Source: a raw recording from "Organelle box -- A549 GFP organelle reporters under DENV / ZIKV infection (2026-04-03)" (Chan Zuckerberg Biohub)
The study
Live human lung adenocarcinoma A549 cells, each well carrying one GFP-tagged organelle marker, were imaged in 3D every 6 h on a spinning-disk confocal, either uninfected (two replicate wells) or infected with dengue or Zika virus.

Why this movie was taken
It is one field from the Zika well (D1) of the LAMP1 set, which has 9 Zika, 8 dengue and 18 uninfected fields, collected for comparison across conditions. It was not chosen for what it shows. Left panel: GFP-tagged LAMP1, a lysosome marker, as a maximum projection that may not span the whole cell depth; it is reduced in size, shown with gamma 0.7, and its brightest parts can saturate. Right panel: label-free phase of the same field, one plane. Scale 0.352 µm per pixel, so each panel is about 210 µm wide. There are only 4 frames, at 0, 6, 12 and 18 h after the first; filming began an unspecified few hours after virus was added, at an unstated dose. No channel reports which cells are infected. Cells can move, divide or detach unseen between frames. Bleaching, drift and focus are uncorrected; fields of one well may overlap and are not independent replicates.

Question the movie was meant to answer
What, if anything, changes in LAMP1 signal and in cell shape, number and position over 18 h in a Zika-infected well, and does it differ from uninfected wells?

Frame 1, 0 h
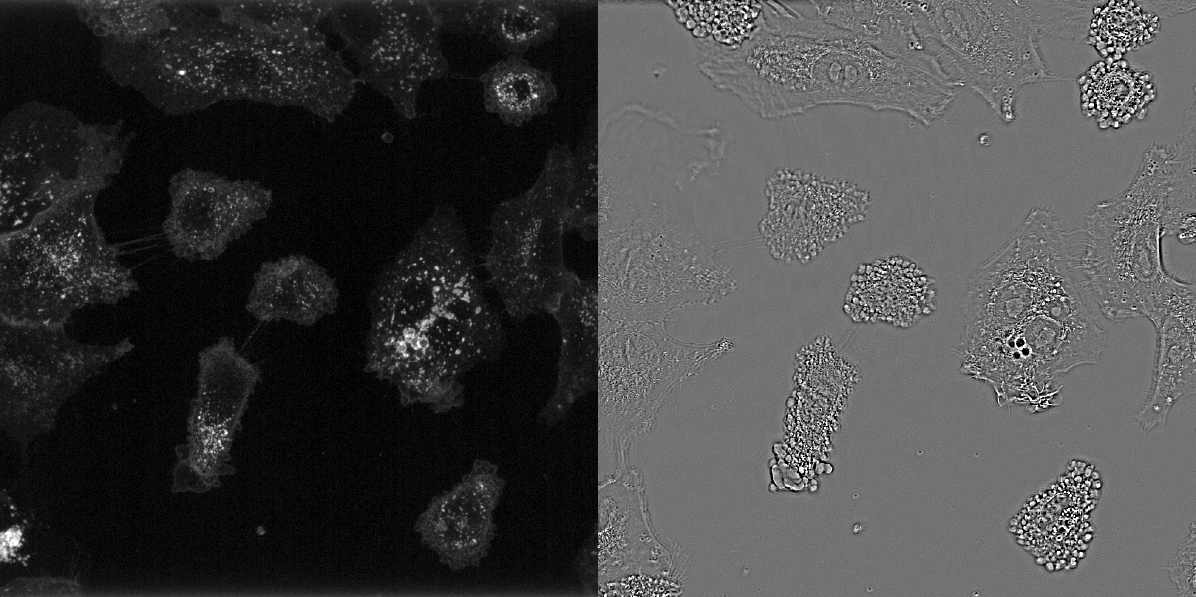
LAMP1 is a heavily glycosylated membrane protein that travels through the Golgi, partly via the plasma membrane, to late endosomes and lysosomes. The GFP tag therefore marks the membranes of the cell's degradative compartment, which motors move along microtubules. Zika depends on this route: in other work it enters by endocytosis, fuses from acidic endosomes and then replicates on ER membranes. The experiment asks whether lysosomes, cell shape and cell number change as infection proceeds.

Lysosomes now sit as discrete puncta through the cytoplasm and spare the nuclei, while fainter LAMP1 outlines whole cells, probably from a surface pool. The sparse population is already mixed. Some cells are flat and well spread; others are compact, with knobbly, bleb-like surfaces in phase, yet most of these still hold distinct puncta. Thin membrane strands, either retraction fibres or intercellular bridges, join some neighbours. One elongated cell gathers its lysosomes toward one end. One large spread cell carries LAMP1-ringed vesicles several micrometres across, next to dark phase bodies, suggesting swollen or fused endolysosomes.

Rounding and blebbing could reflect infection, but also incomplete spreading, handling stress or early death. With no infection marker or pre-virus frame, this is a starting point, not evidence of a viral effect.

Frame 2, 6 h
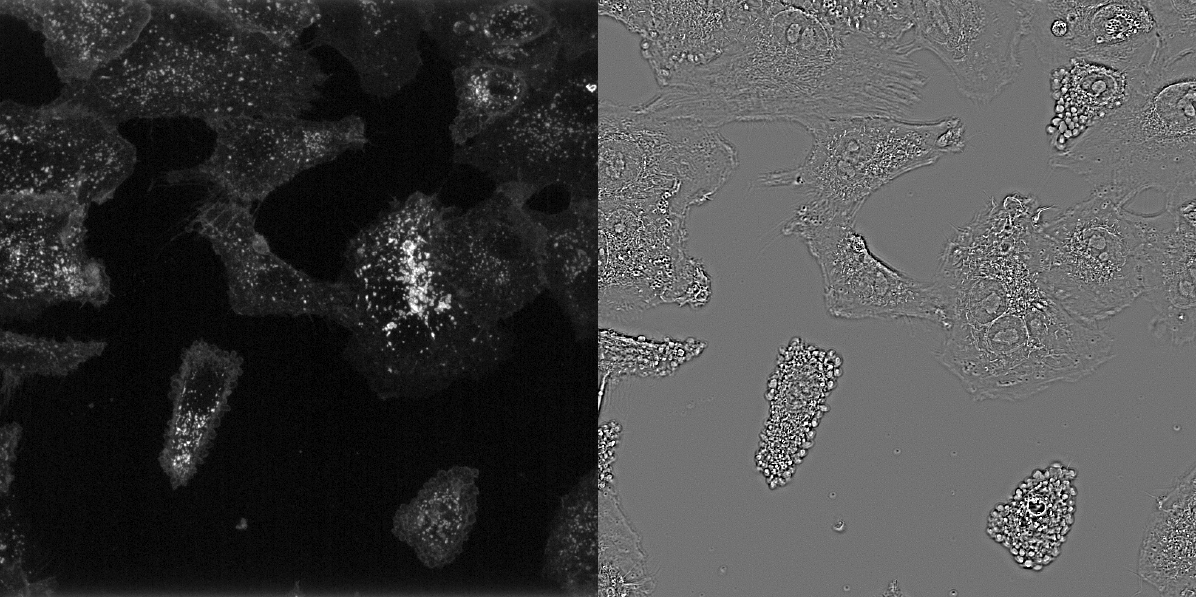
Cells switch between blebbed and spread states in both directions, so blebbing here is not simply a one-way path to death. Two well-spread cells with clear nuclei lie where two compact, knobbly cells were, most likely the same cells after re-spreading, although 6 h unseen leaves room for replacement by migration. Two rounded cells near the top right have also partly flattened, one keeping knobs along one edge. Conversely, a cell at the left edge that was flat with a thin tail is now narrow and covered in blebs, its tip in nearly the same place, so it has probably retracted. Incomplete spreading alone cannot explain that case; reversible contractile blebbing fits both directions. The elongated cell and the compact cell below remain blebbed, and the elongated one still holds its lysosomes toward the same end.

The large cell, which has three nuclei, now packs bright LAMP1 compartments into a dense column running from the nuclei out toward its upper margin, with short rows radiating from it, probably along microtubules. The cytoplasm on the far side of the nuclei is nearly empty of them. The conspicuous cluster of large rings is gone, though at least one ring around a dark body remains within the column, so fission, content loss or remodelling was incomplete. Most neighbours keep scattered puncta, so this is one cell's rearrangement, not a field-wide response attributable to Zika.

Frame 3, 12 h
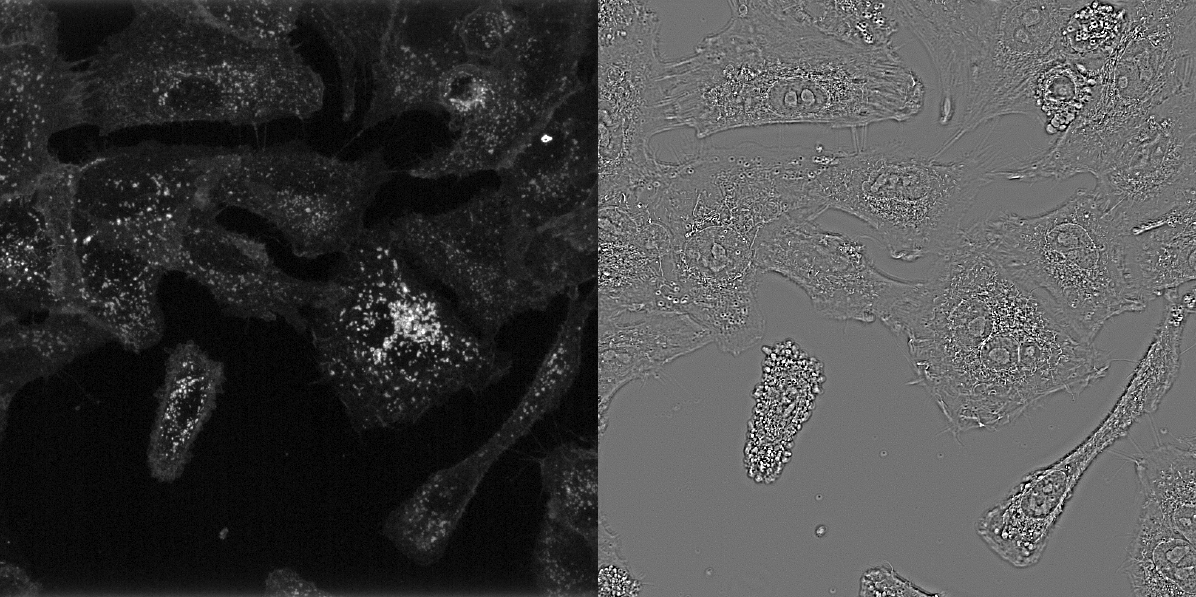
Cells are still spreading and migrating into contact, so adhesion and motility remain intact 6 h later. Cells from the left now meet the central pair, narrowing the gaps between them. The compact, blebbed cell at the lower right has probably become the long, tapered cell there, now with a clear nucleus and an extension toward neighbours, and a flat cell again occupies the left edge where a blebbed one lay, although unseen replacement is possible in both cases. That again favours reversible blebbing over early death, but the change is not one-way: the isolated elongated cell stays knobbly, and the two cells near the top right look more compact and blebbed than before.

The cell with three nuclei has drawn its main LAMP1 cluster back from the margin to sit against the nuclei, probably near the microtubule-organising centre: the share of its bright LAMP1 signal lying more than 12 µm from a nucleus falls from about half to about a quarter. Small bright compartments have meanwhile reappeared in the cytoplasm on the far side of the nuclei, nearly empty 6 h earlier, so the cell redistributes lysosomes around its nuclei while the net shift is inward. In the isolated blebbed cell, lysosomes now lie along much of the body, so their earlier gathering at one end was not fixed. Neighbours keep scattered puncta, so no uniform lysosomal response appears, and infection status remains unknown.

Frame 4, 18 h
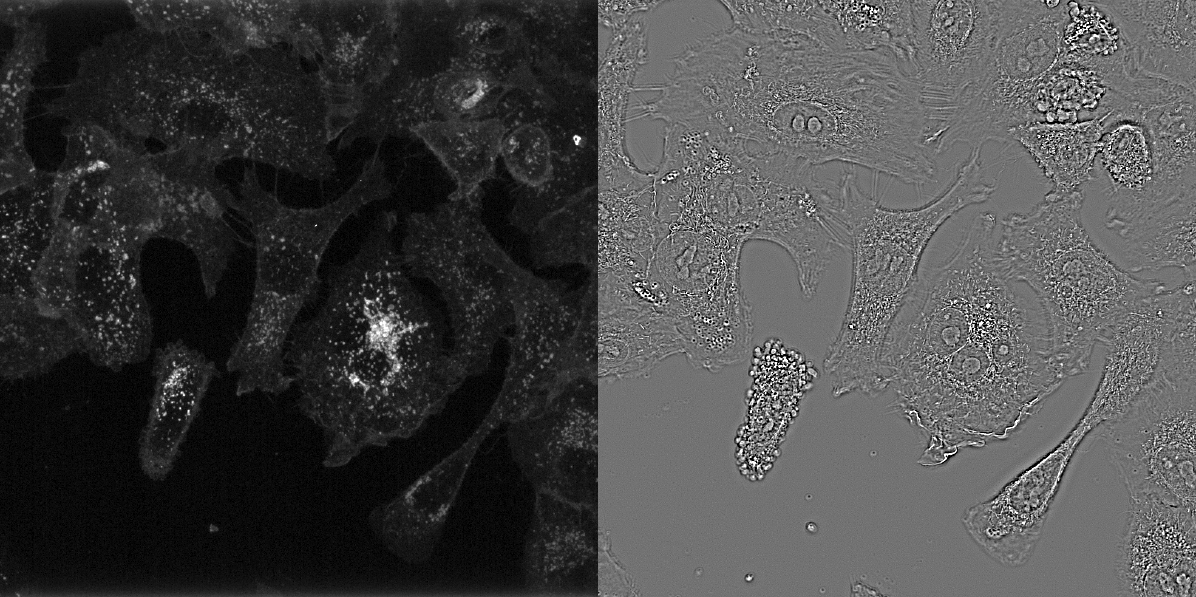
Cells keep remodelling their contacts, and the contact gained by 12 h is partly undone. The central pair has separated: one of the two, though which cannot be told across 6 h unseen, is now a three-armed cell tied to its left neighbours only by thin strands, probably retraction fibres. The other may have joined the left group. Meanwhile the large flat cell above has spread downward, closing part of the gap beneath it.

In the cell with three nuclei, LAMP1 compartments have drawn further inward, wrapping the nuclei with short radiating arms; only about a tenth of the bright signal now lies more than 12 µm from a nucleus, against about a quarter at 12 h. Small puncta still dot the periphery. Continued net minus-end transport, probably by dynein, would explain this. The cell's lower margin is folded, suggesting ruffling or retraction.

The isolated blebbed cell persists with distinct lysosomes, arguing against rapid lysis, but they now gather toward its upper end, opposite to where they began. At the upper right two cells remain blebbed, and the lower one has condensed its LAMP1 from a loose ring around the nucleus into one bright bar, perhaps tight juxtanuclear clustering. Next to them lies a newly rounded, granular cell with a smooth rim rather than blebs. Most neighbours keep scattered puncta. Without an infection marker, none of this can be assigned to Zika.

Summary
Lysosomes are mobile degradative compartments whose position reflects transport along microtubules; cell shape depends on adhesion and the actin cortex. At 0 h, flat cells and about eight compact, blebbed cells coexisted, most with scattered LAMP1 puncta. By 6 h, two spread cells lay where two compact cells had been, probably the same cells re-spread, while a flat cell at the left edge had probably retracted and blebbed. By 12 h, neighbours had made more contacts, a blebbed cell at the lower right had probably become a long, tapered one, and two cells at the upper right had blebbed again. By 18 h, some central contacts had parted while others persisted, about three blebbed cells remained, and a smooth rounded cell had appeared at the upper right. One elongated cell stayed blebbed in all four frames without visible lysis.

The large cell with three nuclei changed its lysosomes most. LAMP1-ringed vesicles about 3 µm across at 0 h gave way at 6 h to a dense column reaching from the nuclei toward one margin. The cluster then drew in around the nuclei: the share of bright LAMP1 more than 12 µm from a nucleus fell from about half at 6 h to a quarter at 12 h and a tenth at 18 h, probably through net minus-end transport.

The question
In this field, LAMP1 changes conspicuously in a few cells: the trinucleate cell, the isolated blebbed cell and one upper-right cell. Most neighbours keep scattered puncta, and typical LAMP1 brightness over cells ends where it began. Cells cover about half the field at 0 h and three quarters at 18 h. Contacts rearrange, and drift of about 16 µm, entry and exit prevent a reliable count of division or death; no widespread loss is evident.

Three uninfected fields from two wells behave similarly. Cell cover rises there too, from 56–78% to 93–96%, starting denser; in two other Zika fields it rises from 66–76% to 85–96%. LAMP1 puncta per cell area fall by about 15–30% in every field measured, infected or not. Blebbed cells and cells with bright, dense LAMP1 clusters occur without virus, although blebbed cells are more numerous in this sparse field at the start. I find no clear Zika-specific change, but a few fields and no infection marker could miss one, especially in a minority of cells. Limited death would fit other work in which wild-type A549 confluence was unaffected six days after low-dose Zika infection (PMC7349056), though dose and strain here are unstated.

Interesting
1. The persistently blebbed cell reverses its lysosome distribution while staying in place on the substrate: nearly all LAMP1 lies in the lower two thirds at 0 and 6 h, along the body at 12 h, and mostly in the upper third at 18 h. The dark nuclear zone seems to shift the opposite way, so nucleus and lysosomes may exchange places. Confidence is high for the reversal, moderate for transport rather than rotation. Minute-scale 3D imaging with nuclear and microtubule labels would test it.

2. Extensive blebbing appears reversible in both directions. Confidence is moderate because identities were not followed across 6 h; in fibrosarcoma cells, some cells bleb spontaneously, and drug-induced blebbing reverses on washout (PMC10778383). Continuous tracking with caspase and membrane-integrity reporters, plus ROCK inhibition, would separate contractile blebbing from death.

3. The trinucleate cell replaces large LAMP1-ringed vesicles with a juxtanuclear cluster, suggesting vacuole resolution and lysosome recruitment. The rearrangement is clear; its mechanism and any link to multinucleation or infection are guesses. Frequent imaging with an acidity dye and a fluid-phase cargo, then viral envelope staining and comparison with uninfected multinucleate cells, would test these ideas.

